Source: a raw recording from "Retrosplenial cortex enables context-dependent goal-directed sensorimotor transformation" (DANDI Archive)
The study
Thirsty head-fixed mice learn to lick for water within 1 s of a brief deflection of one whisker, but only while one of two background noises plays; licking after a tone is always rewarded. The authors ask how context changes the flow of cortical activity from sensation to movement.

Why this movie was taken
It is one of many task sessions, not chosen for what it shows. Awake mouse PB185, left dorsal cortex through the cleared skull, widefield; single cells are not resolved. jRGECO1a (line inferred): brighter means more population calcium, but blood volume and movement also alter brightness. One greyscale dF/F panel, black -3.1%, white +7.0%, relative to each pixel's 25th percentile; no haemodynamic, motion or bleaching correction. Anterior right, lateral up, midline along the bottom; the top right corner is outside the brain. Approximate atlas positions (x from left, y from top, %): whisker S1 (36,42), whisker S2 (34,26), auditory (26,18), tongue/jaw S1 (61,41), tongue/jaw M1 (74,52), anterolateral motor (80,66), whisker M1/M2 (70,81), retrosplenial (43,90). 200 frames, 0-29.85 s, each averaging 15 raw frames (about 0.15 s); 27.8 µm pixels, enlarged 2x. Brown noise (whisker rewarded). 2.9 s whisker, no lick; 12.2 s tone, first lick ~12.7 s, water; 21.0 s no-stimulus trial, no lick. No laser listed; other movements not listed.

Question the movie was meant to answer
Does dorsal cortical brightness change around the whisker, tone and no-stimulus trials or at other times, and where and when?

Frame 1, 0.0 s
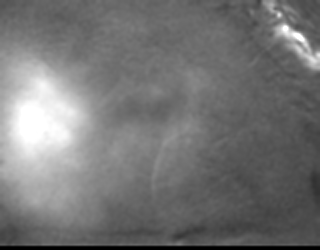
The dorsal cortex of this awake mouse is a sheet of linked areas. Deflecting a right whisker should drive left whisker S1 and S2 through brainstem and thalamus; these areas project to whisker motor cortex, and licking recruits the anterolateral and tongue/jaw motor areas. The tone reaches auditory cortex at the lateral edge. jRGECO1a reports pooled calcium in cell bodies and neuropil, smoothed by the indicator's slow decay. Brown noise marks whisker licks as rewarded, so the session tests whether sensory activity spreads into motor areas, and the upcoming whisker trial ends without a lick.

Now, almost 3 s before that stimulus, the cortex is already active in one place. A posterior territory behind whisker S1, probably visual cortex and its higher areas by position, is strongly raised, with its core at the top of the display range and a weaker shoulder reaching toward the midline. Whisker S1 and the frontal motor areas stay near baseline, so this is not brain-wide activation. Spontaneous activity, visual input or an arousal change could produce it; a local blood-volume contribution remains possible. The bright rim at the anterolateral edge lies at the preparation border and probably reflects movement or optics rather than neurons.

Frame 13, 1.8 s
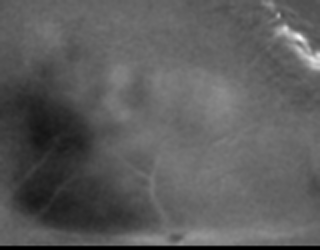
The posterior cortex moves from sustained activity through a brief field-wide rise into abrupt quiet before any whisker stimulus, so this is ongoing brain-state or visual dynamics, not a task response. Its putative visual territory flickers, dimming at 0.3 s and recovering by 0.6 s. By 1.2 s auditory, retrosplenial, whisker S1/S2 and limb cortex are all raised by 3-4%, a broad recruitment that suggests arousal, though the bright vessels and midline show a blood signal within it. It weakens at 1.5 s as a brief patch appears in front of whisker S1/S2.

The fall that follows has two tempos. Retrosplenial cortex declines steadily from 1.2 s, whereas visual cortex holds near +3% until 1.7 s and then drops below baseline within 0.15 s, so the two are not simply switched off together. The visual drop probably means that many neurons stopped firing together, with calcium clearing as drive was withdrawn; a change in arousal, movement or visual input could cause it, and blood volume alone would usually change more slowly. Somatosensory cortex, including near tongue/jaw S1, is now only slightly raised, and frontal motor areas are near baseline. The coming whisker deflection will therefore meet an already shifting cortex.

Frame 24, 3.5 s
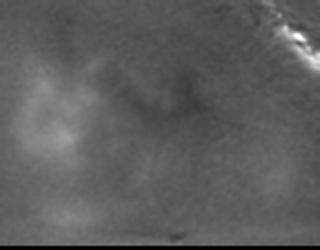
The whisker deflection at 2.9 s is followed within about 0.1-0.2 s by a brief paired activation of whisker S1 and S2, the expected first cortical step. Their tissue rises by 2-3% between the frame containing the stimulus and the one starting at 3.0 s, as one focus at the posterior part of whisker S1 joined to an arm reaching S2. It drops by half by 3.1 s, returns weakly in the same two places at 3.3 s and has faded by 3.5 s. Two focal responses in whisker S1 and S2 are what a single-whisker deflection evokes in similar trained mice (PMC8285666), and these foci lie where other whisker trials in this mouse show them.

The attribution is probable rather than certain, because spontaneous activity was already moving through somatosensory cortex. A patch strengthened around whisker S1/S2 at 2.1-2.4 s, and a strong focus then appeared further forward at 2.7 s, probably in a face or anterior whisker representation, and largely vanished by 2.9 s; a backward-spreading wave could therefore contribute. Visual cortex dipped repeatedly to the display floor over 2.1-2.9 s, then recovered to about +2% by 3.5 s.

At 3.1 s medial, limb and frontal cortex rise weakly as the anterolateral rim shifts, so a small movement may have followed the deflection. No strong frontal motor activation develops, consistent with the absence of a lick: sensory activity arrives but does not spread into sustained motor activity here.

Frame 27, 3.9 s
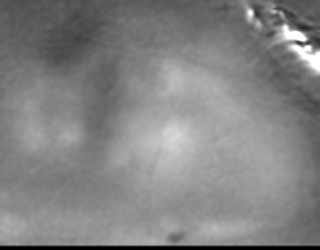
Somatosensory and frontal motor cortex now switch on together, about 0.7-1 s after the deflection, too late for a direct whisker response. A small patch appears at the front edge of whisker S1 at 3.6 s. By 3.8 s activity covers most of the anterior half, including tongue/jaw S1, the motor areas and the medial frontal strip, and it is stronger still at 3.9 s. Its peak lies anteromedial to whisker S1, probably in limb S1, with a second focus laterally, probably in a face area.

The likeliest cause is body or facial movement, or an arousal shift, sending sensory feedback and motor signals across many areas. The anterolateral rim changes abruptly at 3.8 s, which supports movement and means motion or blood signals may add to the brightening. With no lick recorded, motor-area activity here is not evidence of one. Visual cortex stays modestly raised, while auditory cortex and the posterior edge of whisker S1 stay low, so this is not a uniform brain-wide rise.

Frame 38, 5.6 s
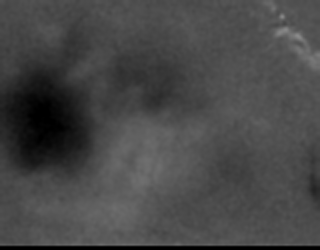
The broad activation narrows into a strong, sustained response in probable limb S1, as if a general movement or arousal signal gave way to feedback from the limbs or trunk. Limb S1 surges by 4.2 s and stays near or beyond the display ceiling through 5.0 s, while the frontal motor areas and medial strip fade from about 4.5 s. Its peak shifts medially and backward, perhaps from forelimb toward hindlimb or trunk representations, as a step or postural adjustment might produce. Shifts at the anterolateral rim fit movement, but none was scored. Whisker S1 is raised by only 2-3%, partly as a flank of the limb response, so a delayed whisker response is unlikely. A narrow active strip also stands out between auditory cortex and S2, perhaps a body part of secondary somatosensory cortex.

Limb S1 declines steeply from 5.0 s and is nearly at baseline by 5.6 s. The putative visual cortex, still raised at 5.3 s, then collapses far below baseline within about 0.3 s, repeating its earlier fall. Retrosplenial cortex instead declines in parallel with limb S1, still about +2.5% at 4.8 s and near baseline now, while only the extreme posteromedial corner dips early. Abrupt loss of visual or arousal-related drive is plausible for the visual fall.

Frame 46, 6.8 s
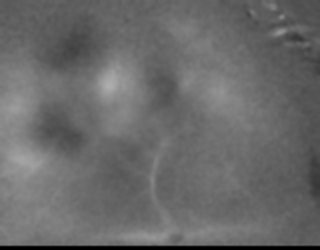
Posterior cortex passes through a deep, widespread quiet period and then recovers in rapid stages, with no task stimulus, so this is probably a spontaneous brain-state transition. Putative visual cortex drops below the display floor by 5.7 s, and a medial posterior strip including retrosplenial cortex falls with it, about 0.15 s after the visual collapse. Low activity also takes in whisker S1 and the somatosensory cortex between it and tongue/jaw S1, and by 6.3 s merges with the visual trough, while frontal motor areas change little.

Recovery has an order. Auditory and medial cortex, including retrosplenial, are back above baseline by 6.5 s, when the area just ahead of whisker S1 is still deeply low; orofacial cortex follows by 6.6 s and visual cortex by 6.8 s. Such steps are too fast for blood volume alone and suggest that groups of neurons resumed firing in sequence, perhaps with arousal or movement, as the altered anterolateral rim hints. Lateral whisker S1, near S2, rises focally at 6.6-6.8 s, possibly from self-generated whisking, while auditory cortex dips again. A medial vessel and the midline brighten more gradually from 6.0 s, which points to a slower haemodynamic contribution.

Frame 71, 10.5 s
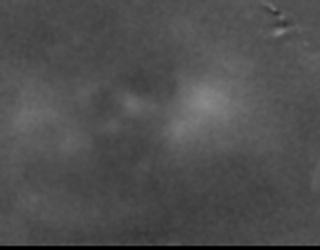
Between trials, anterior and posterior cortex trade activity with no task stimulus, so this is probably ongoing state or self-generated behaviour. At 7.4 s the posterior half, including whisker S1 and auditory, visual and retrosplenial cortex, is raised while cortex around tongue/jaw S1 and M1 is low. Within about a second this reverses: at 8.3 s tongue/jaw S1 climbs to about 3% as visual and retrosplenial cortex drop to -1.5%, and by 8.4 s the activity spans from the front of whisker S1 to orofacial motor cortex, still present but weaker at 8.7 s. The alternation is loose, since both ends are raised at 9.3 s while auditory cortex dips. Visual cortex then peaks at 9.9 s as tongue/jaw S1 dips, and by 10.5 s visual cortex has mostly faded while tongue/jaw S1 recovers modestly, extending toward limb S1.

No lick is listed here, so the orofacial activity may reflect chewing, grooming or internal drive. The anterolateral rim stays similar from 7.4 s, so gross motion is a weaker explanation for these swings. The bright medial vessel and midline fade by about 8 s, consistent with a slow blood-related signal ending separately.

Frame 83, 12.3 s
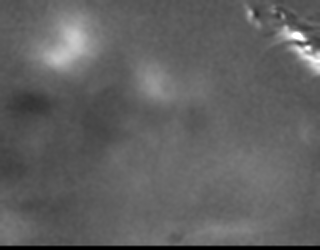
The tone switches on auditory cortex, the most sharply localised response so far. A faint two-lobed patch is already present in the frame spanning the 12.2 s onset, and by 12.3 s it fills auditory cortex with a rise of about 3%, probably neighbouring auditory fields driven through the thalamus. The anterolateral rim shifts at 12.3 s too, so a movement begins almost with the tone, but a larger shift at 11.4 s brought no such patch, so motion does not explain it well.

Before the tone, orofacial and motor cortex went through a deep shutdown. Tongue/jaw S1 and M1 fell below baseline by 11.1 s and reached the display floor at 11.2-11.3 s, with anterolateral motor cortex and the front of somatosensory cortex also low; all returned to about baseline by 11.4 s as the rim jumped and retrosplenial, visual and limb cortex rose. This looks like a spontaneous pause ended abruptly by movement or arousal, and it came about a second before the tone. A focal patch in front of whisker S1, probably a face representation, peaked at 12.0 s, dipped, and is back more weakly. Lateral visual cortex is slightly low, but it had already fallen in the frame spanning tone onset, so cross-modal suppression is doubtful. The anterolateral and tongue/jaw motor areas are raised only about 1%, about 0.3-0.4 s before the first lick.

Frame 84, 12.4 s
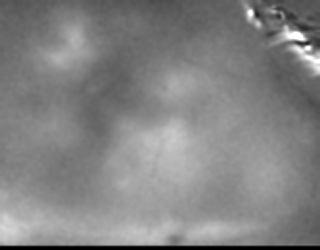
Within about 0.15 s, activity spreads from auditory cortex alone to much of the dorsal cortex, as the tone response gives way to what is probably arousal and preparation for movement. Auditory cortex keeps its two-lobed pattern but is already weaker, so its response is largely a brief onset. Probable limb S1 rises most broadly, along with the medial strip from retrosplenial to frontal cortex and a frontal motor area between anterolateral and whisker motor cortex. The focus in front of whisker S1 now lies further forward, nearer tongue/jaw S1, perhaps because a neighbouring face area has been recruited.

This precedes the first lick by about 0.1-0.3 s, so feedback from that lick cannot drive it. Earlier movement can: the anterolateral rim jumped at 12.3 s and is still shifting, and tones alone can trigger whisking with a small whole-body twitch in mice (PMC13326863). Jaw, whisker or postural movement is therefore a strong candidate for the limb and medial rise, and motion may add to the brightness; blood volume responds more slowly. The posterior edge of whisker S1 stays low, so recruitment is selective. Lateral visual cortex has recovered, making its dip brief.

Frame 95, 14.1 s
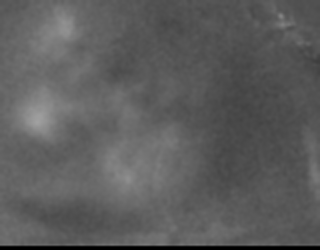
Around the first lick, cortex enters a broad movement state that contracts into probable limb S1. By 12.8 s limb S1, the orofacial focus near tongue/jaw S1 and the medial frontal strip rise sharply, and the motor areas are moderately raised. This fits licking and reward-related arousal with sensory feedback, although the activation began before the lick. Limb S1 peaks at 13.2 s; frontal motor areas and the medial strip collapse by 13.5 s, too fast for blood volume alone.

Limb S1 outlasts them, its centre moving backward by 13.8 s, probably from forelimb toward hindlimb or trunk, before nearly returning to baseline. The no-lick episode at 3.9-5.6 s took a similar course, so postural movement probably contributes to both; the changing anterolateral rim supports movement. Whisker S1 stays comparatively low at the peak.

Auditory cortex loses its tone response by 12.8 s, dips around 13.5-13.8 s and partly recovers. A lateral visual focus strengthens as frontal activity ends and persists at 14.1 s, while a medial posterior band dips.

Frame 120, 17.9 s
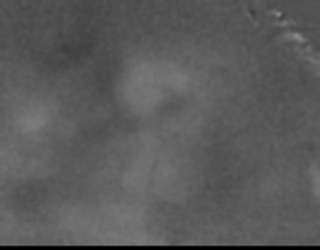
Orofacial cortex goes through a deep, brief shutdown about 2 s after the first lick. By 14.7 s tongue/jaw S1 falls to the display floor and the low activity reaches into tongue/jaw M1, yet both are near baseline by 15.3 s. A pause or end in licking, withdrawing tongue and jaw feedback, could explain this, but later licks are not listed, and an equally deep orofacial drop at 11.2-11.3 s, before the tone and its lick, shows that licking need not be involved. Blood-volume dimming after reward is a weaker explanation, because recovery is rapid and limb S1, the strongest earlier responder, is not the centre of the dip. The anterolateral rim also shifts, so movement may contribute.

Activity then moves posteriorly. The lateral visual focus, which outlasts the shutdown, widens by 15.9 s and stays broad at 16.5 s while cortex just behind tongue/jaw S1 dips again. Retrosplenial cortex dips briefly at 16.2 s with visual cortex raised; at 17.0-17.1 s visual cortex falls below baseline together with the most posterior retrosplenial strip, while the part further forward stays raised. Coupling between the two is therefore loose.

At 17.4-17.6 s tongue/jaw S1 climbs to about 3%, with limb S1 and the motor and medial frontal areas raised by 2-3%, as the anterolateral rim jumps: a weaker, shorter version of the activation around licking. No lick or stimulus is listed, so a body or facial movement is likely. By 17.9 s most differences are weak.

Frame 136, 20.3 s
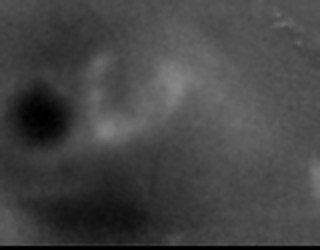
Before any no-stimulus trial marker, visual, whisker and orofacial cortex switch on and off in sequence, so this is ongoing brain state or behaviour rather than a task response. Putative visual cortex surges at 18.6-19.1 s while whisker S1 falls, and retrosplenial cortex is raised by 19.1 s. The anterolateral rim shifts then, so movement may contribute.

Visual activity has mostly faded by 19.5 s. At 19.8 s tongue/jaw S1 and M1 drop sharply, then recover by 20.3 s as lateral visual cortex falls below the display floor and retrosplenial cortex dips deeply. The orofacial drop resembles those at 11.3 and 14.7 s, though shallower, and comes over 7 s after the first lick, so recurring spontaneous down-shifts now look likelier than the end of licking. Their focal, rapid course makes blood volume alone unlikely.

Activity now borders whisker S1, including the probable face area ahead of it, while its lateral core stays low. Neighbouring body or parietal areas may be active, perhaps with local suppression.

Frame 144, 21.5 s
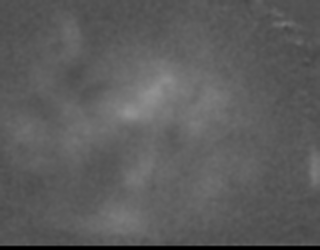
Posterior cortex passes through another deep quiet period and recovers in stages, probably a spontaneous state change, since nothing is delivered at the 21.0 s no-stimulus marker. By 20.4 s the low activity widens from putative visual cortex and deepens in retrosplenial cortex. Retrosplenial cortex recovers first and is slightly raised by 20.9 s, but visual cortex stays below the display floor through 21.0 s and is near baseline by 21.3 s. That late, rapid rebound resembles the one at 6.6 s and suggests renewed firing more than blood volume. The anterolateral rim changes at 20.9 s, before the marker, so movement or arousal may have begun the switch.

As visual cortex returns, auditory cortex brightens modestly without a tone, and a focus appears ahead of whisker S1, probably in a face area. By 21.5 s it extends back along the anteromedial edge of whisker S1, perhaps from facial movement. Frontal motor areas show no strong activation, consistent with no lick.

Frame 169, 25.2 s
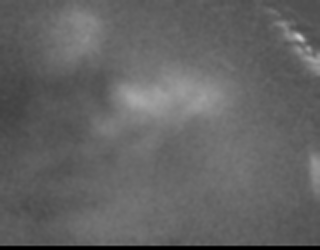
A probable movement, then a posterior shutdown that includes whisker S1, then facial somatosensory activation follow one another; nothing is delivered, so these are probably self-generated movement and spontaneous state change. At 21.8-21.9 s limb or trunk S1 and retrosplenial cortex rise to about 3% as the anterolateral rim jumps, some 0.8 s after the no-stimulus marker and with frontal motor cortex only weakly raised, so a postural movement is likelier than an attempted lick. At 22.1 s lateral visual cortex, the probable face area ahead of whisker S1 and limb or trunk S1 are active together, and by 22.6 s limb S1 has fallen and medial cortex near retrosplenial is low. At 23.4 s the face area stays raised within a ring of low activity, perhaps from surround inhibition.

By 24.0 s visual cortex, whisker S1 and that face area are depressed, while frontal motor areas change little. Recovery by 24.6 s favours renewed firing over blood volume, and retrosplenial cortex rebounds above baseline.

By 25.2 s a band runs from the front of whisker S1 to tongue/jaw S1, plausibly feedback from whisking or orofacial movement, as the stronger rim change suggests. Auditory cortex, low at 24.9 s, also rises without a tone, more diffusely than at 12.3 s, so brightness there is not by itself a tone signature. Posterior visual cortex is back near baseline.

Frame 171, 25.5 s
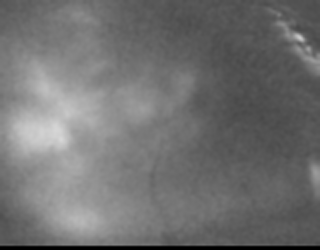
Activity runs from orofacial cortex through whisker S1 to visual cortex within about 0.3 s. With no stimulus delivered, this is probably another spontaneous or arousal-linked burst, perhaps with whisking. The tongue/jaw end of the band is strongest at 25.2 s and weakens at once, but whisker S1 does not: at 25.4 s it rises to about 3%, one of its highest levels in the movie, with one focus at its front edge and another at its medial-posterior edge. Auditory, retrosplenial and visual cortex brighten in the same frame. By 25.5 s whisker S1 is fading and putative visual cortex surges to its peak, with an arm running laterally and forward that may be higher visual areas, while retrosplenial cortex stays raised as a narrower patch.

The order fits a fast front-to-back wave, but several distant areas rise together at 25.4 s, so shared drive with different delays fits as well; frames 0.15 s apart cannot separate these. The anterior half dims, consistent with brief facial feedback ending. The rim is brightest at 25.4 s, so movement may contribute, but the continuing focal visual surge points to calcium more than to motion or blood volume.

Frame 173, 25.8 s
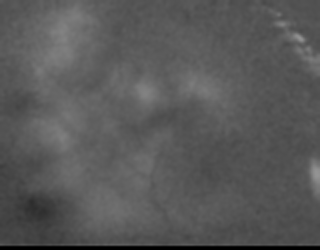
The posterior surge ends almost as fast as it began, so it was a brief burst rather than a sustained state. Putative visual cortex loses much of its signal by 25.6 s and keeps only a weak remnant at 25.8 s, and the retrosplenial focus fades with it. Their joint fall supports withdrawal of a shared drive, probably arousal or visual input, and is faster than blood volume would usually allow. A small medial posterior area just behind that focus then dips well below baseline, perhaps through local suppression, so the shutdown is uneven and so far shallower than that at 24.0 s.

Auditory cortex outlasts the burst, forming a more distinct patch at 25.6 s and staying modestly raised without a tone. Somatosensory activity contracts into two weak foci, one at the front of whisker S1 and one further forward, probably facial, bordered medially by low activity. Residual facial feedback could explain them. Frontal motor areas stay quiet, and the rim dims only slightly, so motion is a weak explanation for the collapse.

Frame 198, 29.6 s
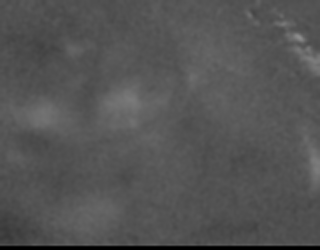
Posterior cortex first completes the shutdown that was only partial at 25.8 s: by 26.4 s putative visual cortex and a medial posterior area are deeply low, while frontal and orofacial cortex are weakly raised. By 27.0 s visual cortex has largely recovered, and whisker S1, bordering S2, lights up alongside auditory cortex and a weaker band from tongue/jaw S1 toward whisker M1/M2; whisker S1 peaks near 3% at 27.2 s as retrosplenial cortex joins. No stimulus is listed, so this is probably self-generated whisking or an arousal shift engaging linked sensory and motor areas. The rim also changes, so motion may add some signal, but the patch is focal. Joint whisker sensory and motor activity is therefore not by itself a sign of a whisker trial.

That activity then breaks up. The strongest somatosensory focus lies ahead of whisker S1 at 27.6 s, probably in a face area, and tongue/jaw S1 takes over briefly at 27.9 s. Retrosplenial cortex flickers, raised at 28.4 s, low at 28.5 s and raised again by 28.9 s, so it is not in one sustained state. A face area ahead of whisker S1 brightens again at 29.1-29.3 s as the rim shifts slightly, plausibly a small facial movement. By 29.6 s only faint whisker S1, visual and retrosplenial patches remain, with frontal motor areas quiet.

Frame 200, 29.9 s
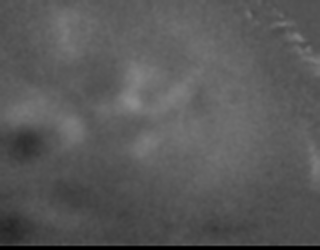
Facial somatosensory and auditory cortex become active together as the recording ends. No stimulus is listed, so this is probably self-generated facial movement or another spontaneous shift. At 29.7 s a focus appears ahead of whisker S1, probably in a face area, as lateral whisker S1 near S2 dips, perhaps through local suppression. By 29.9 s that focus has split into weak arms around a dimmer core, one at the front of whisker S1, while a small patch persists in probable limb or trunk S1.

Visual cortex divides: its more medial part falls about 1% below baseline while neighbouring areas stay raised, and retrosplenial activity fades. Tongue/jaw S1 and motor cortex rise only weakly. The rim barely changes, so motion explains little of this.

Across the movie, two sensory responses stand out from the ongoing activity by place and timing: the brief paired whisker S1/S2 rise at 3.0 s, which stayed without a lick, and the auditory response at 12.3 s, which was followed by broad activation around licking. Most other changes, often larger, fell outside the trials, so single-trial brightness is a poor guide to task processing unless place and timing are both checked.

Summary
The dorsal cortex is a set of linked sensory and motor areas whose activity reflects stimuli, movement feedback and internal state together. In this awake mouse, activity was rarely still. Putative visual cortex started strongly active (0.0 s), then repeatedly fell and rebounded, with deep lows around 2.1-2.9, 5.6-6.3, 20.3-21.0 and 26.4 s. Retrosplenial cortex was only loosely coupled to it. Orofacial cortex also shut down briefly, most deeply at 11.2 and 14.7 s, before and after the lick.

The whisker deflection at 2.9 s was followed by a brief paired rise in whisker S1 and S2 at 3.0 s. Somatosensory and frontal motor cortex switched on later, from 3.6-3.9 s, then activity narrowed into probable limb S1 until about 5.3 s, with no lick. The tone filled auditory cortex by 12.3 s. Limb S1, orofacial and medial frontal cortex followed from 12.4 s, before the first lick at about 12.7 s, and limb S1 was at its ceiling by 13.0-13.3 s. Later, facial, whisker and limb S1 were active without stimuli (17.5, 21.8, 25.4, 27.2 s), probably from self-generated movement. The speed and focal shape of most changes favour calcium over blood volume; in a calcium-insensitive control mouse local changes of this speed were about four times smaller. The signal is still uncorrected.

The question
Largely answered for this one clip. Brightness clearly changes, and two changes match a stimulus in place and time. At 3.0 s whisker S1 and S2 rise together by 2-3%, the sharpest local rise of the recording in both, where other whisker trials in this mouse also respond; earlier work describes the same pair of foci (PMC8285666). Because a spontaneous burst lay just ahead of whisker S1 at 2.7 s, this is probable rather than certain. At 12.3 s auditory cortex responds to the tone, followed by broad sensory, medial and motor recruitment at 12.4-13.3 s around licking. The broad rise at 3.8-3.9 s is late and probably movement-related. Around the no-stimulus marker nothing is locked: visual cortex was low before 21.0 s and recovered by 21.3 s, and limb and retrosplenial cortex rose at 21.8 s with a rim shift. Changes as large or larger occur outside trials (0.0, 5.6, 11.2, 25.5 s). With one trial of each type and one context, the movie cannot show how context routes activity.

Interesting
1. Putative visual cortex falls and rebounds within about 0.3 s (falls at 1.8 and 5.6 s; rebounds at 6.8 and 21.2 s), with retrosplenial cortex often leading, lagging or recovering first. This could mean arousal-linked or visual drive is switching. I am fairly sure of the pattern, unsure of the cause. Test with pupil and face video, darkness, electrode recordings and haemodynamic correction.

2. Limb S1 outlasts frontal motor activity and its peak moves backward both without a lick (3.9-5.6 s) and after the tone (12.4-14.1 s), and the two sequences look alike across the whole cortex. The rim shift at 12.3 s shows that movement probably began before the first lick. A shared postural movement could explain both, so some apparent lick activity may be body feedback. Moderately sure; test by tracking limbs and regressing their movement across many trials.

3. Auditory cortex also brightens without a tone, sometimes alongside whisker S1 (25.4, 27.2 s) and sometimes with whisker S1 low (6.5, 24.2 s). The tone response is set apart by its focus, about twice as sharp as any of these, rather than by brightness alone. Self-generated sound, movement signals or arousal could drive the others. Low confidence; test with a microphone, whisker video and masked or reduced hearing.

